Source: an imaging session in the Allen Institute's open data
# Between the pictures: deep visual cortex in a mouse that sprints and stops

A picture flashes for a quarter of a second and the screen returns to grey. In this patch of mouse primary visual cortex, the response is not yet over. More than a third of the neurons that care which picture was shown are most active after it has gone. Some fire late in the blank interval, mainly after particular pictures, and fall nearly silent when the picture comes back. The cortex holds a faint trace of what it has just seen, mostly in cells other than those that first reported it.

The mouse was unusual too. Its job was to lick when the picture changed, and by its score it seemed to be guessing. In fact it began braking about a fifth of a second after a change, but often ran too fast to stop and lick in time. As it sprinted and stopped, the activity of its visual cortex swung about twofold every five seconds.

## The circuit and the experiment

Primary visual cortex receives the eye's signals through the thalamus, chiefly in layer 4. Excitatory cells in layer 5, just below, combine input from across the cortical column and send results to other areas and to structures that guide movement. Local inhibitory cells and the brain's arousal systems regulate both layers.

This Allen Institute session followed 184 excitatory neurons 375 µm below the surface, roughly where layer 4 gives way to layer 5, in a field about 350 by 400 µm. The cells made the calcium indicator GCaMP6f and were imaged 31 times a second. An "event" below is a sharp rise in calcium, probably a short burst of spikes, and "activity" is the summed size of events. Many single spikes go unseen.

The mouse, a 111-day-old male on a running disc, knew the eight natural pictures from 15 earlier sessions. For an hour, a picture appeared for 250 ms every 750 ms, repeating until another replaced it. A lick about 150 to 750 ms after the change earned water, while an early lick postponed the change. Occasionally a flash was left out. Five minutes of grey screen came before and after the task, and ten showings of a 30-second film ended the session.

The surrounding mesh of axons and dendrites adds its own glow to each cell. Where this matters, a second figure marked "strict" counts only clear events that survive a much stronger removal of that background. The strict figure may discard some real shared activity.

## Three groups of cells take turns

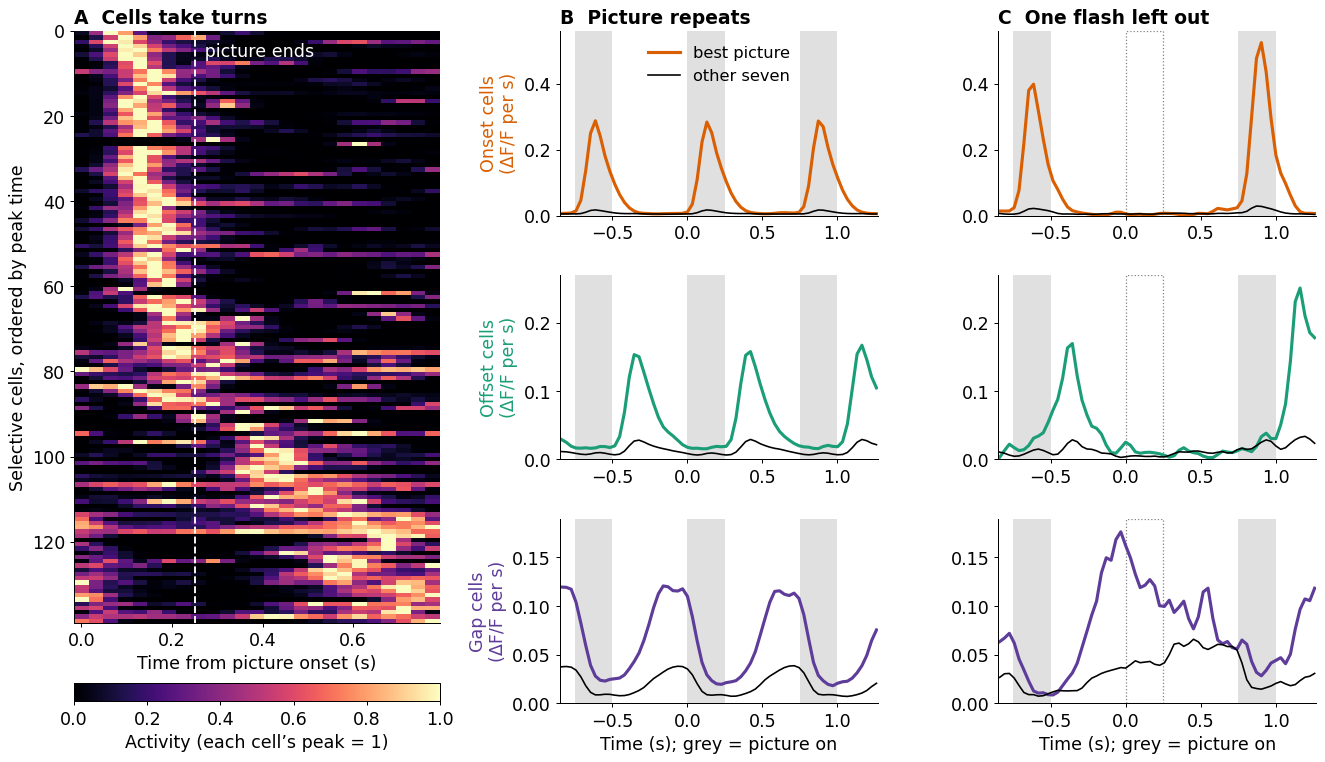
Of the 184 cells, 139 distinguished among the pictures at the time they were most active. Eighty-six were onset cells, peaking about 160 ms after the picture appeared. Twenty-six were offset cells, peaking at about 440 ms, soon after it vanished. Twenty-seven were gap cells, peaking at about 650 ms, when the screen had been blank for 400 ms. The strict counts were 68, 21 and 20. The two later groups shade into each other (panel A), but timing was a steady trait: 86% of cells fell into the same group in separate halves of the trials.

The late cells were nearly as consistent in their tastes as the early ones. Their profiles across the eight pictures correlated at about 0.9 between separate sets of trials, against 0.95 for onset cells. Their late preferences were only weakly related to anything they did while the picture was on (0.28). Gap cells were about three times as active after their best picture as after the others (panel B).

On a single flash, the population's events identified the picture 82% of the time, where chance is 12.5%. Activity 300 to 550 ms after the picture ended still identified it 28% of the time (strict: 27%), and shuffled labels rarely exceeded 14%. Lingering calcium in onset cells does not explain this, since the other cells alone reached 26%. Pupil size and gaze gave a slight clue to the picture (up to 18%), but the late trace survived allowing for them, for running and for brain movement.

Offset cells probably respond to the return to grey, which is a visual event of its own: each dark patch brightens and each bright patch dims. Gap cells are too slow for that account to be comfortable. A plausible guess is that certain pictures inhibit them strongly and that they rebound as the inhibition wears off, though their best picture silenced them no more than the others did. A slow after-response inherited from the retina or thalamus would look much the same.

## Gap cells run on when the picture fails to come

When a gap cell's best picture returned, its activity fell to 20% of the level just before. When the flash was left out, activity stayed at 76% of that level, with a wide uncertainty of 50 to 117% (panel C). So the arriving picture is what cuts the firing short. Onset cells stayed silent during an omission and did not replay the picture that was due.

Nine cells were more active during omissions than during ordinary flashes (strict: six), and eight of the nine were gap cells. They need not be detecting a broken expectation. A cell that each picture suppresses will simply keep firing when no picture arrives.

The pattern of activity during the 164 omissions identified the preceding picture 24% of the time, against a shuffle limit of 17%. The trace was fading: just over a second after the last picture ended, gap cells favoured their best one only 1.3-fold (strict: 1.7), too little to be sure of.

Electrical recordings in the same task have found cells that are suppressed by pictures and ramp up between them, more often in deep layers (Nitzan and Buzsáki, 2025). That study found these cells unselective among pictures. It could still read out a picture shortly after it ended, but not during an omission. In the upper layers, such ramps are common in VIP inhibitory cells and rare in excitatory cells (Garrett and colleagues, 2020). The gap cells' selectivity is therefore the most unexpected result of the session. Calcium imaging favours bursts, and bursts may be more selective than total spike counts.

Gap cells gave no clear sign of predicting their picture. When a different one replaced it, they were about six times as active as during a repeat (strict: three), but changes between other pictures raised them by a similar factor. They were weak after a picture's first showing, but about as weak after repeats at which the mouse stopped to lick. Nothing here shows that the animal uses the trace as a memory.

## Bursts are rare and preferences are stable

The median cell produced about two events a minute during the task (strict: 0.7). A typical calcium transient raised fluorescence by 29% and lasted 0.36 s at half height, while the largest one in a hundred exceeded 140%. An average flash drew events from only 3.5 cells, about 2% of the population. Nineteen cells supplied half of all activity.

The median selective cell answered its best picture with an event on 7% of showings. Only six did so more than half the time, and one did 99% of the time. Events in the eight most informative cells identified the picture on 68% of flashes, against 62% for the other 176 together.

The code is broader than these bursts suggest. Even on showings without an event, about seven in ten onset cells brightened slightly more for their best picture, typically by under 2%, probably through isolated spikes. With such small rises included, the population identified 94% of flashes, and still 85% without its eight best cells.

Preferences changed little over the hour. Between the first and second halves, 101 of the 139 selective cells kept the same best picture, compared with 114 between interleaved sets of trials, where only chance variation matters. A readout learned in one half-hour was 80% correct in the other, against 82% for interleaved trials. Response strength moved more: 46 cells changed over twofold between halves, compared with 28 between interleaved sets. Slow movement of the tissue could account for some of that.

Familiar pictures are known to evoke weaker and more selective responses than new ones in the upper layers (Garrett and colleagues, 2020). A reasonable guess here is that stable connections fix what each cell prefers, while inhibition keeps all but the best-matched cells below the threshold for bursting.

## The cortex registers changes that the score calls misses

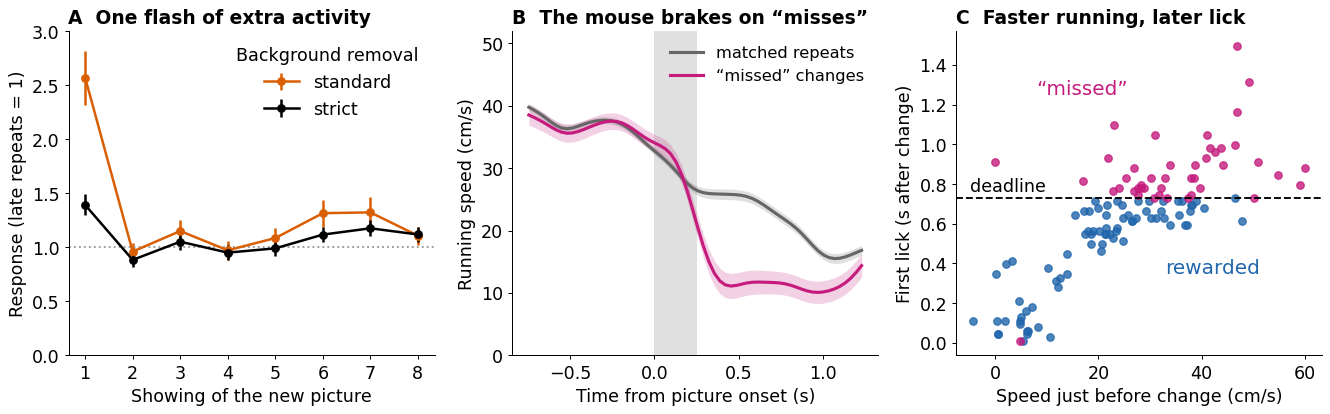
A changed picture evoked 2.6 times the activity of a repeat seen at the same running speed and the same time since the last lick. The strict figure was only 1.5, so much of the apparent boost may belong to the surrounding axons and dendrites. The excess appeared about 100 ms after the change (strict: 160 ms) and was gone by the second showing (panel A).

Cells that answered a picture dependably gained 1.5-fold when it was new (strict: 1.1). The great majority, which answered it on fewer than 5% of repeats, gained four- to fivefold (strict: 2.5) and supplied about 60% of the excess.

A flash that followed an omission was also enlarged, 1.7-fold (strict: 1.3), although the picture was the same. This suggests that inputs tire with use and recover with rest, and that rested inputs lift marginal cells over threshold. Models with such depressing synapses reproduce both neural responses and mouse errors in this task (Hu and colleagues, 2021).

The mouse scored on 77 of 161 changes (48%), and also on 10 of 23 sham changes in which the picture stayed the same (43%). In 14 of the hits, licking began within 150 ms, too early to be a reaction. The cortical response was no weaker on misses. It identified the new picture on 94% of misses and 97% of hits.

The legs show that the mouse noticed. When running faster than 20 cm/s, it came almost to a halt after 83% of changes, against 30% of matched repeats. Braking was detectable at about 190 ms, shortly after the extra cortical activity. Even on misses it halted 73% of the time, against 20% (panel B).

The animal almost never began licking at speed, and the faster it was going, the later it licked (rank correlation 0.76; panel C), much as when nothing changed (0.67). On 37 of the 84 misses, the lick came after the deadline but within about a second of the change. That is 44%, against 8% for matched repeats. Many misses were thus changes that had been seen and answered late. Whether these particular cells trigger the braking remains open: larger responses went weakly with harder braking, but the link vanished under the strict measure.

## The cells follow stopping and starting more than speed

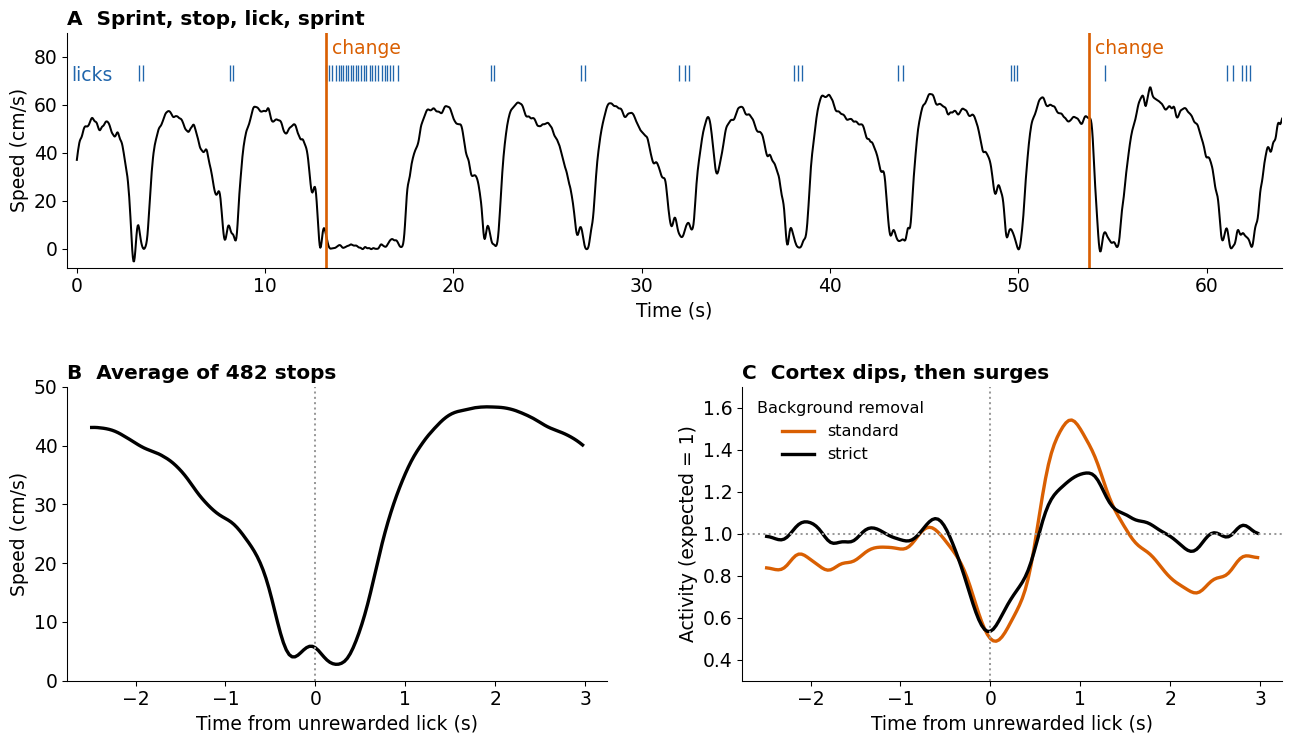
The mouse also licked on a schedule of its own. It sprinted to about 54 cm/s, slowed, licked and set off again, with a median of 5.2 s between bouts of licking. It covered nearly a kilometre in the hour and cut short 491 of 680 trials by licking early. This rhythm probably explains its many responses to sham changes.

The cortex followed the cycle even when the picture stayed the same. Across 482 unrewarded stops, activity fell to 55% of what the pictures alone would predict (strict: 59%). A second later, as the mouse accelerated, it rose to 145% (strict: 125%). At full speed it was back to 80% (strict: 98%). Of the 94 most active cells, 81 were more active during take-off than during the stop.

Speed alone explains little of this. The mouse moved at about 34 cm/s both during take-off and in the later part of a sprint, yet only take-off brought a surge. Averaged over the task, activity was only 14% higher during running than standing (strict: 26%).

The brain shifted by 6 to 7 µm with each stop, which can move cells out of focus. However, among active cells whose resting glow brightened at the stop, 39 of 47 still had less activity then than at take-off. Loss of focus is unlikely to be the main cause.

Eye movements may account for part of the surge, perhaps by moving the picture onto fresh inputs. In the 15% of take-offs with a rapid eye movement, activity reached about 250%, against 130% in the rest (strict: 170% and 113%). The remainder may be a pulse of arousal, since the pupil widened too. Running is known to raise visual responses, and VIP cells that inhibit other inhibitory cells are one proposed route, although that simple account fitted recordings in darkness and failed during visual stimulation (Dipoppa and colleagues, 2018). As for the dip, braking cannot be separated from licking.

## A film wakes the quiet majority

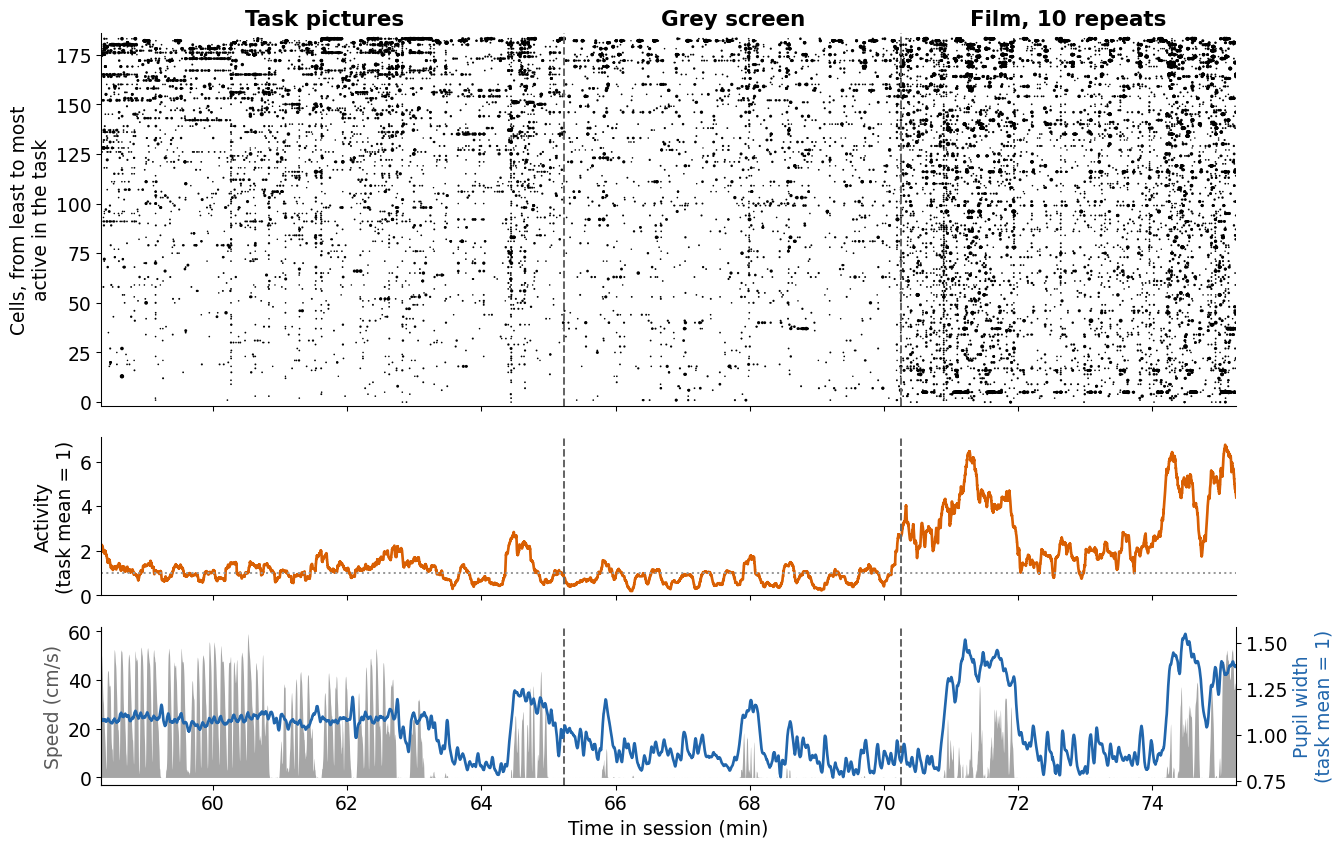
The cells were capable of far more than the task drew from them. The film, which earned no reward, evoked 3.2 times the task's activity (strict: 2.0). Although it filled only 7% of the session, 99 of the 184 cells produced their largest transient during it. In all, 119 cells responded at repeatable moments, including 29 of the 45 that fell into none of the three picture groups. The rise came abruptly with the film, which argues against slow drift in the recording.

Twice during the film the resting mouse roused itself and ran, and its pupil widened by about half. The same frames then evoked 2.4 times as much activity (strict: about 2.3). Responses also became more repeatable: two aroused showings three minutes apart correlated at 0.58, against 0.23 between quiet showings. The gain was still 2.2 in the 15 s when the pupil was wide but the mouse stood still, though nearly all of that time lay within two seconds of running.

During the task, activity rose modestly with pupil size (correlation 0.23, allowing for speed and time in the session) and hardly depended on speed (−0.11; strict: about zero). The opening grey period, when the mouse ran almost constantly with a small pupil, was the quietest part of the session, though there was then nothing to see.

Arousal may therefore set the gain of these cells, but two episodes cannot separate it from locomotion. Neither is the whole reason for the film's strength, since even quiet viewing gave 2.1 times the task's activity (strict: 1.4). The film moves, contains many more scenes and is probably less familiar. This session cannot say which of these matters most.

## Cells with the same preference fluctuate together, slightly

Beyond what the picture and the animal's behaviour explained, cells varied almost independently from flash to flash. Pairs more than 30 µm apart had a mean correlation of 0.024 (strict: 0.004). The strongest shared pattern accounted for under 4% of the variation.

There was some structure within this. Cells with the same best picture and the same timing correlated at 0.043, against 0.020 for cells preferring different pictures (strict: 0.012 and 0.003). They remained more alike on the grey screen, at 0.038 against 0.024. Cells sharing a preference were no closer together than others, about 170 µm apart on average.

Fewer than 1% of some 14,000 pairs correlated above 0.2, and these stayed partly coupled on the grey screen. Several lay in one small neighbourhood and may share light from a passing dendrite. The wider pattern fits weakly linked, intermingled groups with common input. Similarly tuned cells are known to connect preferentially in the upper layers, but correlations alone cannot show such wiring here.

## What one session can say

These results come from one plane in one mouse, with familiar pictures only. Sixteen pairs of neighbouring cells may be partly the same cell, though removing the doubles left picture identification unchanged. Some mice of this line show epilepsy-like discharges, which often spare visual cortex (Steinmetz and colleagues, 2017); none appeared in this field during the grey periods.

The main open question concerns the gap cells. Rebound from inhibition should follow unfamiliar pictures too, and should keep its delay when the blank interval is lengthened. A learned prediction should depend on training and shift with the expected time of the next flash. For now, rebound is the simpler explanation.

